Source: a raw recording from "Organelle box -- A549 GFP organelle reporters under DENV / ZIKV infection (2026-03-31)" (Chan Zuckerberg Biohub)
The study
Live A549 human lung adenocarcinoma cells, each well carrying one GFP-tagged organelle marker, were imaged in 3D every 6 h on a spinning-disk confocal, in two uninfected wells, one Dengue-virus well and one Zika-virus well per marker.

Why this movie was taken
It is one of 9 fields from Dengue well C5 with this marker; the collection also has 9 Zika fields (D5) and 18 uninfected fields (A5, B5) for comparison. Nobody chose it for what it shows, and it may be uneventful. Left: GFP-tagged CLTA, a marker for clathrin-coated vesicles, as a maximum projection that may not span the whole cell depth (gamma 0.7, fixed contrast; the brightest parts can saturate). Right: label-free phase, one plane, reconstructed from brightfield. There are only 4 frames, at 0, 6, 12 and 18 h after the first; filming began a few hours after virus was added, dose not given. Scale 0.352 µm per pixel. No channel reports which cells are infected. Cells can move, divide or detach unseen between frames. Bleaching, drift and focus are uncorrected. Fields of one well may overlap and are not independent replicates.

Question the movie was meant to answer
In a Dengue-exposed well, what happens, if anything, to the CLTA signal and to cell shape, number and phase appearance over 18 h, and does it differ from uninfected and Zika fields?

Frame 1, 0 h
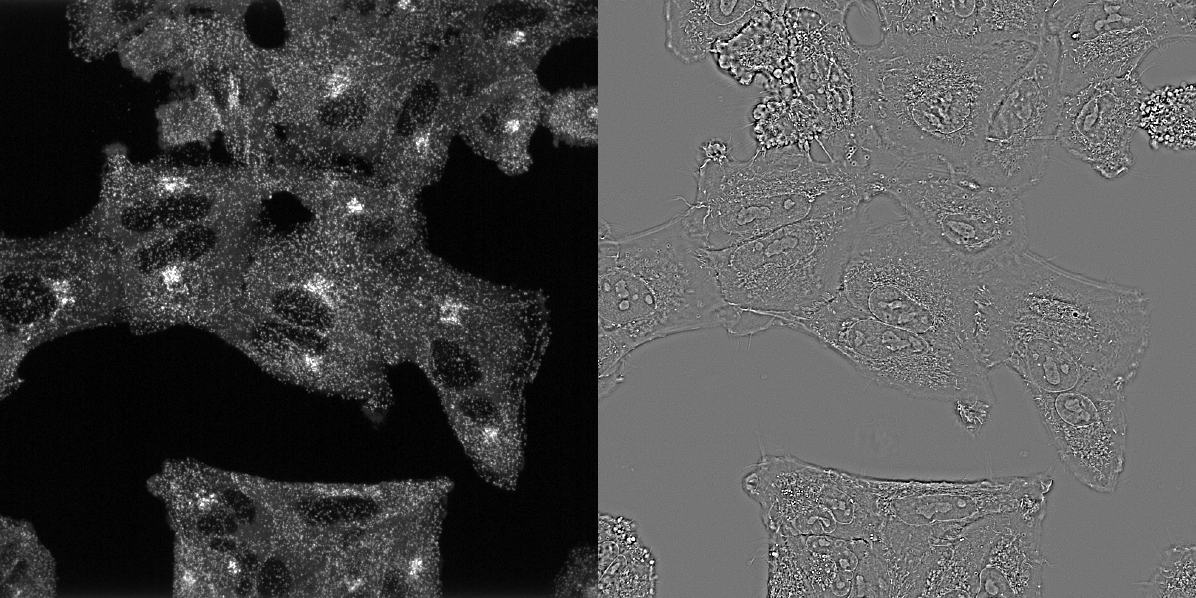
These A549 cells are running clathrin traffic at two main sites. Clathrin triskelia, whose light chain A carries the GFP, assemble from a cytosolic pool into coats that bud vesicles, then disassemble for reuse. At the plasma membrane the coats internalise receptors and cargo; at the trans-Golgi network and endosomes they sort proteins, including lysosomal enzymes. Both pools are visible here: CLTA puncta are scattered across each spread cell, probably mostly surface pits and small endosomal carriers, and a dense cluster sits beside most nuclei, where the trans-Golgi and recycling endosomes normally lie. The fainter haze fits unassembled clathrin. Nuclei exclude the haze, and the puncta over them probably lie above or below in the projection.

In other work, dengue virus commonly enters by clathrin-mediated endocytosis, replicates on remodelled ER and matures through the trans-Golgi. Filming began hours after exposure, so the movie probes later effects on trafficking and survival more than first entry.

Most cells are flat, joined in islands with open space to spread into, and have clear nuclei and nucleoli in phase. A few near the upper islands are compact, coarse and blebbed, yet still carry CLTA puncta and haze, so they keep their clathrin. They may be stressed or dying, or merely retracted or respreading after division; nothing here ties them to infection.

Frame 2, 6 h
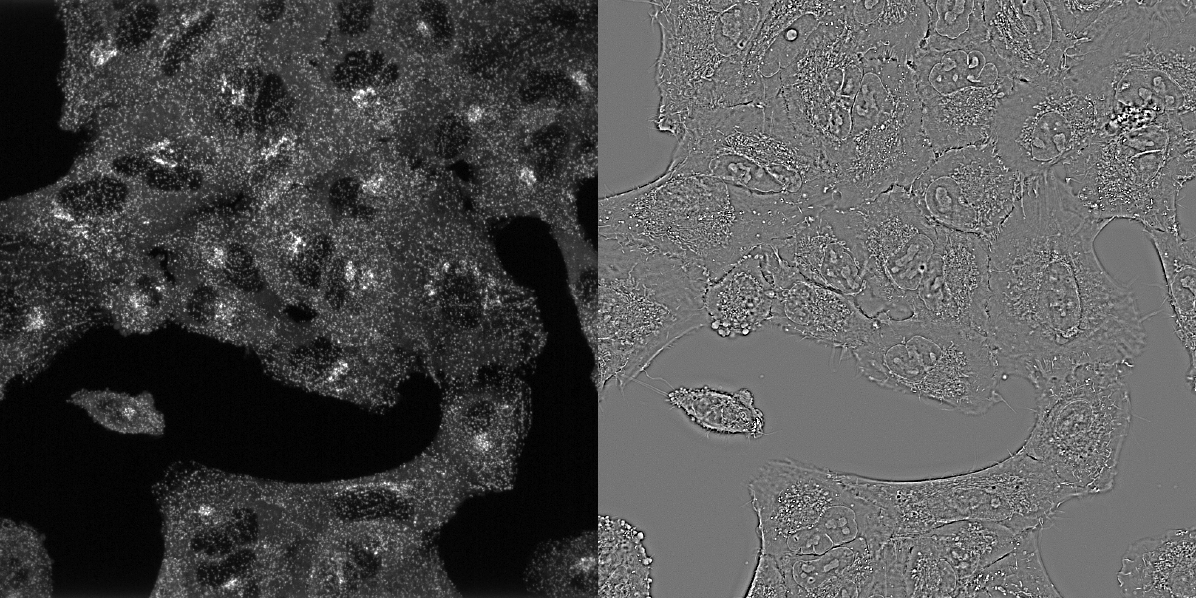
Over these 6 h the A549 cells spread and closed ranks while keeping their clathrin system running. Flat cells now occupy much of the upper gap, raising the covered part of the field from about 59 to 72%. A cell from the middle island has joined the lower one, and the lower island's already smooth upper margin now curves up into it as one concave arc. In other epithelial cells such arcs can be held under tension by actomyosin cables. More nuclei are packed into the upper island, through division, migration or both; the interval hides which. Near the sheet's centre two nuclei abut with CLTA clusters on their outer flanks, an arrangement also seen in pairs at 0 h and expected of sister cells.

CLTA puncta remain abundant, and clusters persist beside most nuclei. Some now look more ribbon-like, perhaps as the trans-Golgi reshapes in moving, crowded cells, so there is no clear loss or dispersal of clathrin coats.

The compact, blebbed cells near the upper left are no longer recognisable; they may have respread or detached. Near the upper right a coarse granular body about 15 µm wide lies over two neighbouring nuclei, possibly surface blebs or a cell remnant. One small, isolated cell and a blebbing cell at the margin still carry CLTA signal. Without an infection marker, none of this can be assigned to dengue.

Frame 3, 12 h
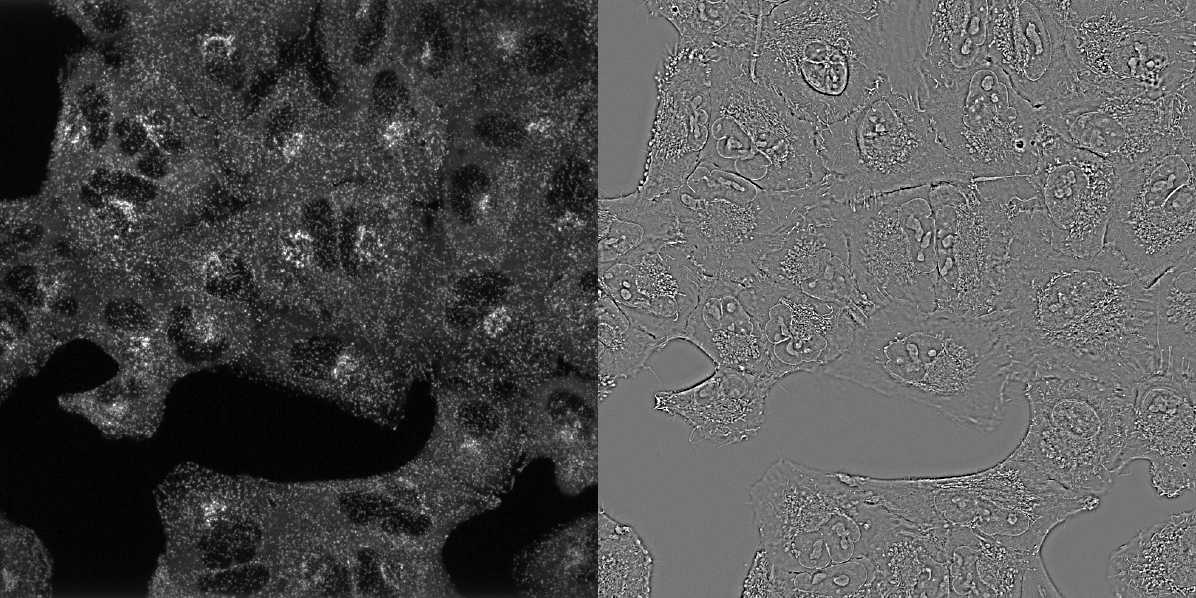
The A549 cells have kept spreading and joining, so the population still behaves like a healthy, growing sheet, now covering about 80% of the field. Cells on both sides of the right-hand gap have met and now form nearly continuous cover there. The small isolated cell has probably flattened and attached to the upper island, since a spread cell now sits in its place, bridged to its neighbours around a small opening. The smooth arc above the lower island has barely advanced, so any tension there is probably balanced by adhesion.

The central pair of nuclei, already abutting at 6 h, are now elongated and pressed side by side, with their CLTA clusters still on the outer flanks. This lasting mirror arrangement suggests sister cells from a division before 6 h, although migration could also pair them.

CLTA puncta and juxtanuclear clusters persist. A few clusters look open or ring-like, within the variety expected of trans-Golgi and endosomal membranes. The blebbing margin cell is no longer recognisable, and no spreading cell death or clathrin loss suggests a dengue effect.

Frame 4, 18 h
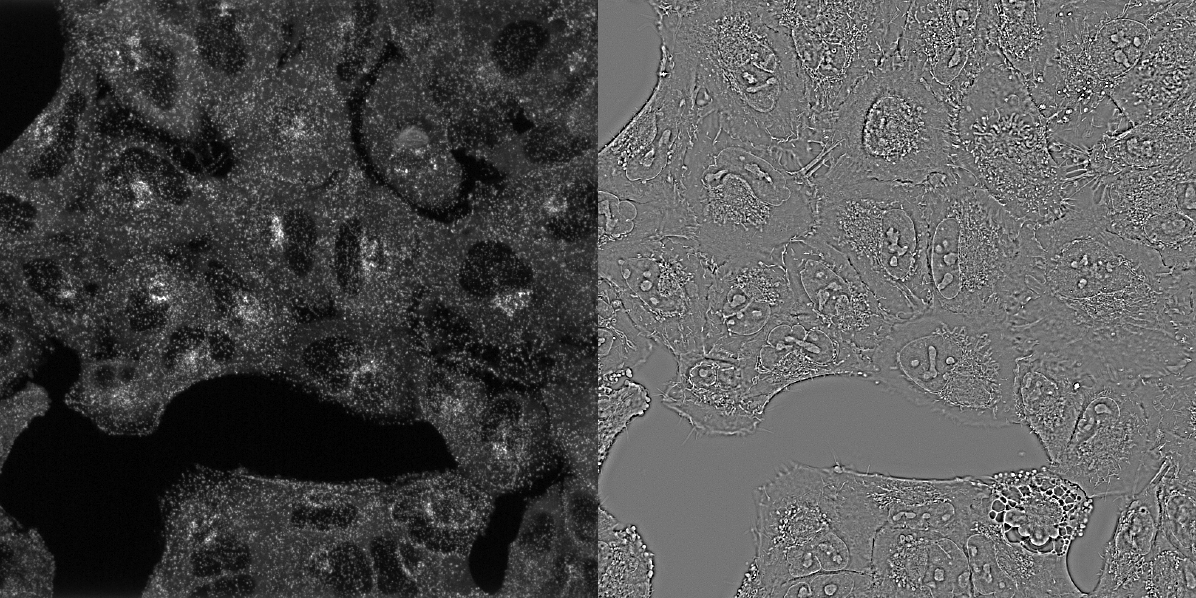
Most of these A549 cells are still healthy and running clathrin traffic, but one is in mitosis and another has become severely vacuolated. In the upper right, a cell has pulled back from its neighbours, leaving a narrow gap crossed in places by fibres. In phase its nuclear outline and nucleoli are gone and condensed chromosome arms radiate in a rosette about 20 µm wide, the arrangement typical of prometaphase (PMC5832872). At the rosette's centre CLTA forms an oval body about 11 by 8 µm, most likely the spindle: tagged CLTA also sits on mitotic spindles in HeLa cells (PMC7875487), where clathrin helps crosslink kinetochore fibres. The cell is still broad, and its clathrin shows several separate bright spots instead of one juxtanuclear cluster, as expected if the Golgi has broken up.

At the lower island's right corner, phase-lucent vacuoles, many 2–5 µm across, crowd around a cell's centre where none were visible at 12 h, yet the cell remains attached and CLTA-positive. They could be swollen endosomes, lysosomes, macropinosomes or ER. In other work, Zika can trigger massive vacuolation with ER dilation (PMC7508361), but stress also vacuolates uninfected cells, so this single cell cannot be assigned to dengue.

The central pair's nuclei have moved apart, from about 10 to 17 µm between centres, consistent with sisters separating. The small left opening has narrowed, and a compact, blebbed cell now borders it. Elsewhere, puncta and juxtanuclear clusters persist, so there is no population-wide clathrin loss.

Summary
Clathrin in these A549 cells cycles between a cytosolic pool and coats that bud vesicles from the plasma membrane, trans-Golgi network and endosomes. At 0 h, CLTA puncta dot the spread cells and a dense cluster lies beside most nuclei, fitting surface pits and small carriers plus a Golgi/endosomal pool. By 6 h, cells had filled much of the upper gap, the middle and lower islands had joined along a smooth concave margin, and a central pair of nuclei abutted with CLTA clusters on their outer flanks, probably sisters. By 12 h cells had nearly closed the right-hand gap. By 18 h the paired nuclei had separated, one attached cell was severely vacuolated, and another was in prometaphase, its chromosomes in a rosette around a CLTA-bright body, most likely the spindle. The compact, blebbed cells of 0 h were unrecognisable by 6 h, their fate unknown. Throughout, the sheet spread and most cells kept both clathrin pools.

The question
Partly answered. In this Dengue-exposed field, CLTA puncta and juxtanuclear clusters persist in most cells, with no population-wide loss or dispersal. From 0 to 18 h mean CLTA signal in cells fell about 20% and puncta density about 11%. Two uninfected fields (one per well) fell 14–16% and about 9–10%, another Dengue field 13% and 12%, and two Zika fields 18–21% and 12–14%, so most of the decline is shared and could be bleaching, focus or crowding. Covered area rose from 59 to 83%, close to the uninfected fields (63 to 89% and 60 to 86%); it reached 74% in the other Dengue field and 60% and 76% in the Zika fields, which began at 51–58%. Most cells stayed flat with clear nucleoli. Abnormal cells were few: blebbed cells at several times and the vacuolated cell at 18 h; uninfected fields also had blebbed or rounded cells, but no comparable vacuolated cell was seen in the five comparison fields. These few fields show no clear Dengue effect. Infection is unreported, so few cells may be infected, and small differences between wells cannot be judged.

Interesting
1. One cell is filled with phase-lucent vacuoles at 18 h, absent there at 12 h, while still attached and CLTA-positive. The vacuoles could be swollen endosomes, macropinosomes or ER, from virus or from stress. The vacuolation is clear; its cause is unknown. Staining for dengue NS3 or dsRNA, with LAMP1 and ER markers, and counting such cells in all 36 fields would test this.

2. A cell at 18 h shows clathrin's second job: CLTA gathers at the centre of a prometaphase chromosome rosette. Mitosis is clear from the chromosomes; that the CLTA body is the spindle is very likely, since tagged CLTA marks spindles in HeLa cells (PMC7875487). A rounded cell in an uninfected field has a similar CLTA streak, so no virus effect is needed. Whether this mitosis proceeds normally is unknown; DNA and tubulin dyes with imaging every few minutes would decide.

3. The middle of the lower island's smooth upper margin stayed within about 1 µm from 0 to 18 h while cells elsewhere closed gaps. An actomyosin cable balanced by adhesion may hold it; this is a guess. Actin labelling, laser cutting or myosin inhibition would test it, with uninfected margins as controls.

